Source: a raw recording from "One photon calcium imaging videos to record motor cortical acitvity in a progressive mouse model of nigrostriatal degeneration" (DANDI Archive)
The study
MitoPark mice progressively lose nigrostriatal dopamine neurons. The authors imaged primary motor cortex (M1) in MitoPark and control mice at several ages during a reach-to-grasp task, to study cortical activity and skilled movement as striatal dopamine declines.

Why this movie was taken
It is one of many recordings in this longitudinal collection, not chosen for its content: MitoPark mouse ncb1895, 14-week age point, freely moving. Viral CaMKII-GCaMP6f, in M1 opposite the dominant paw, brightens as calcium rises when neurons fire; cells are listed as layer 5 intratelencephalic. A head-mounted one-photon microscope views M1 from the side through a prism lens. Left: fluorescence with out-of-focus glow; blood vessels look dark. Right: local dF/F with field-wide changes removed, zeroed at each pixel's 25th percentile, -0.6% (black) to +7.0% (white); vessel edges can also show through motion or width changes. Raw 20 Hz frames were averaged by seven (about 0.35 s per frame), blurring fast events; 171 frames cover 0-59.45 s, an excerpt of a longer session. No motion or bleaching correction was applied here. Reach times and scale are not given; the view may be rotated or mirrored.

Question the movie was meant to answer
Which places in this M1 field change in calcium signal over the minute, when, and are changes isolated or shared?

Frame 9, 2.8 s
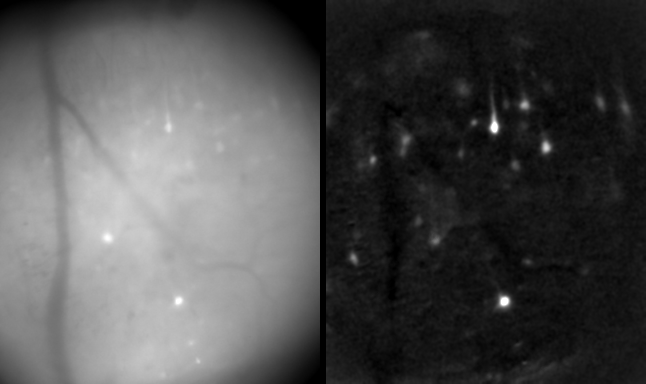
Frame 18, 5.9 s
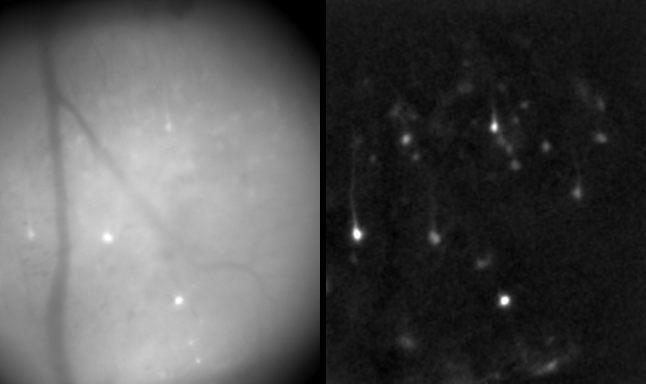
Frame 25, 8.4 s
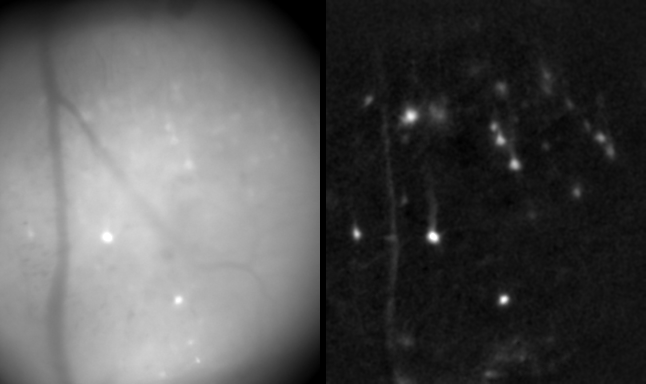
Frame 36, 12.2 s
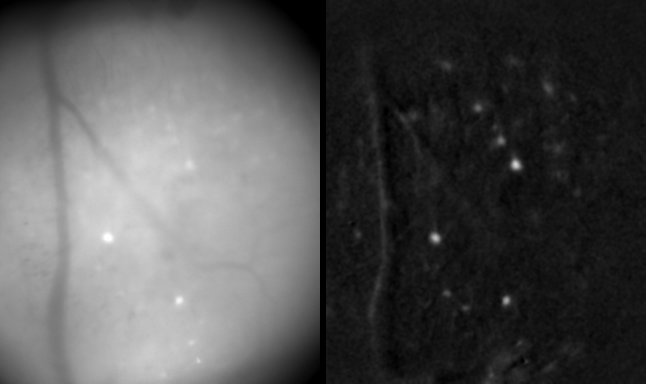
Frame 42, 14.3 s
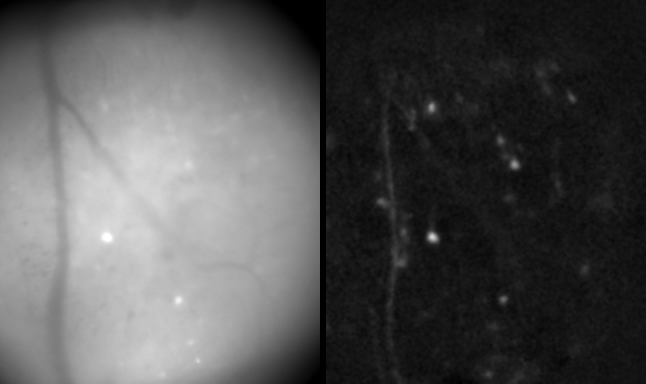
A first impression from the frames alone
A multi-cell pattern from the first three seconds partly reappears about 48 s later, as the formerly dark cell again leaves its dark state. Seen: at 1.4-3.1 s and again at 50.7-52.8 s, signals appear at apparently the same positions: a small trio cell, the tight-row leader (in the later period from 52.1 s), the upper far-side neuron, a spot beyond the large vessel and the small pia-ward neighbour of the formerly dark cell. In both periods the formerly dark cell has just lost its dark disc, and a weak diffuse fan glows above it. The notes record some of the returning cells but not the whole pattern. Inference: this could be an ensemble reactivated by a repeated input or behaviour. The match is partial: the deep cell is high the first time and near baseline the second, and the near-pia teardrop neuron leads only the second time. A serious alternative is shared optics, because the large vessel looks dark in both periods, so the same focal or lateral displacement could favour the same cells. Chance is also possible with many frame pairs to compare; the notes' onset count tests coincidence in time, not repeated membership.

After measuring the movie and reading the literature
Five of 97 spots light up twice
In one minute of imaging in one mouse's motor cortex, 5 of 17 spots active in the first seconds were active again about 48 seconds later, but 12 were not, and the tests disagree on whether this exceeds chance.

The tests that would be needed to call this an ensemble do not support it. Alignment to reaches and a search of the full session cannot be run here: there are no reach times and only one minute. The test of repeated membership, which can be run, came out against it: 5 of 17 early sites are active again in the late period, and after searching all window pairs an overlap this good is expected by chance (P=0.96-0.97).

What is seen is simpler. Five sites (tight-row leader, far-side cell, trio cell, across-vessel spot and pia-ward neighbour of the dark cell) light up in both periods at the same places, with footprints correlating at 0.96-1.00 and slow GCaMP-like decay. Twelve early sites do not return, some of them the brightest. The dark cell barely joins the first bout, and the order changes: the leader is second of four timed sites early and last late. An echo near 18 s involves two sites clearly but weakly, and the whole pattern then does not resemble either bout (r 0.03 and -0.07).

One measure favours recurrence. Z-scored similarity (r=0.279) is the highest of all distant pairs, with search-corrected P=0.014-0.018, also from the left panel and after deduplication. It fails for strong sites (0.14), deconvolved traces (0.24) and strong deconvolved traces (0.82). Without the five sites r drops to 0.094, still above a fixed-window null (p=0.006) but not a searched one (P=0.80).

Could processing have made it? The percentile zeroing and blur subtraction do not create the five rises, which are also in the left panel. The right panel saturates at the leader in A (73% of central pixels), so its amplitude there is a lower bound. Averaging to 0.35 s blurs onset order and may merge events. The excerpt starts after the trio has risen and limits the data to two bouts. One-photon glow without demixing can mix neighbours. Displacement and vessel regression removes the match (r -0.205), but optics at 56 s are nearer to the early period without the pattern, so optics alone is unlikely but not excluded.

The other five movies do not replicate these cells, and their strongest matches contain motion. The nearest known work I opened, PMC10601372, already shows M1 IT cells repeating with movement. What remains is a partial return of five sites in one mouse, cause untested, compatible with shared input or chance.

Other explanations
Chance among sparse, slow transients, about 35%. For: membership P=0.96-0.97 after search; 37/52 s shares more onsets (9, p=0.0007); triads this correlated always occur in shifted data. Against: z-scored P=0.014-0.018.
Recurring ensemble tied to a repeated movement, about 12%. For: identical footprints, weak 18 s echo. Against: no behaviour record, partial membership, changed order.
Displacement, focus or vessel state as sole cause, about 8%. For: vessel contrast is low in both periods (0.887, 0.893; mean 0.899); shift regression cuts r to 0.037, adding vessel contrast gives -0.205; these covariates explain 40-56% of the five sites' variance, against a median of 13% over all sites for shift plus vessel. Against: at 56.4 s optics are nearer to A (distance 1.76) than at 50.8 s (2.01), yet r is -0.07 and four of five sites are low at 55-57 s, though the leader is high (2.03); displacements of about 0.55 px at 12-13 and 22 s do not reproduce the pattern; frame-to-frame correlation with displacement is 0.20 or less in size except the neighbour (-0.34, -0.29). The regressors are slow and low at both ends of the clip, so regression cannot separate cause from coincidence.

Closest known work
Nearest: PMC10601372 (opened, passages), Shinotsuka et al. 2023: a subset of L5a IT cells in mouse M1 forelimb area shows high trial-to-trial correlation for a learned lever pull. Same area and cell class; differs in being two-photon, head-fixed, healthy and aligned to behaviour.
PMC8376248 (opened, passages), Perez-Ortega et al. 2021: recurring ensembles tested with circular-shift surrogates; L2/3 visual cortex, 5 min sessions over weeks.
PMC13252005 (opened, passages): likely source paper, pairwise IT synchrony only.
PMC4575076 and PMC9620742 (search abstracts only): sleep replay of motor cortex ensembles; L5B M1 responses mostly shared across movements.
Left as new: only the setting, namely two bouts in one minute of one freely moving MitoPark mouse, without behaviour. No new principle.

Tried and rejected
The null in a check let opposite ends of the clip become neighbours after shifting (null max mean 0.47, above the observed 0.28); corrected in checks. In a check my search set wrongly excluded the A/B pair itself, so its all-site P=0.003 values are invalid; a check repeats them with the pair included (P=0.013-0.016). The P values correct for window pairs, not for trying several measures. The triad's fixed p below 1/300 is post hoc and rejected. Focus alone was judged unlikely from the 55-57 s windows. I withdraw my earlier statements that the onset order is conserved and that the match is only the five sites. Other movies' similarities were not used as replication.

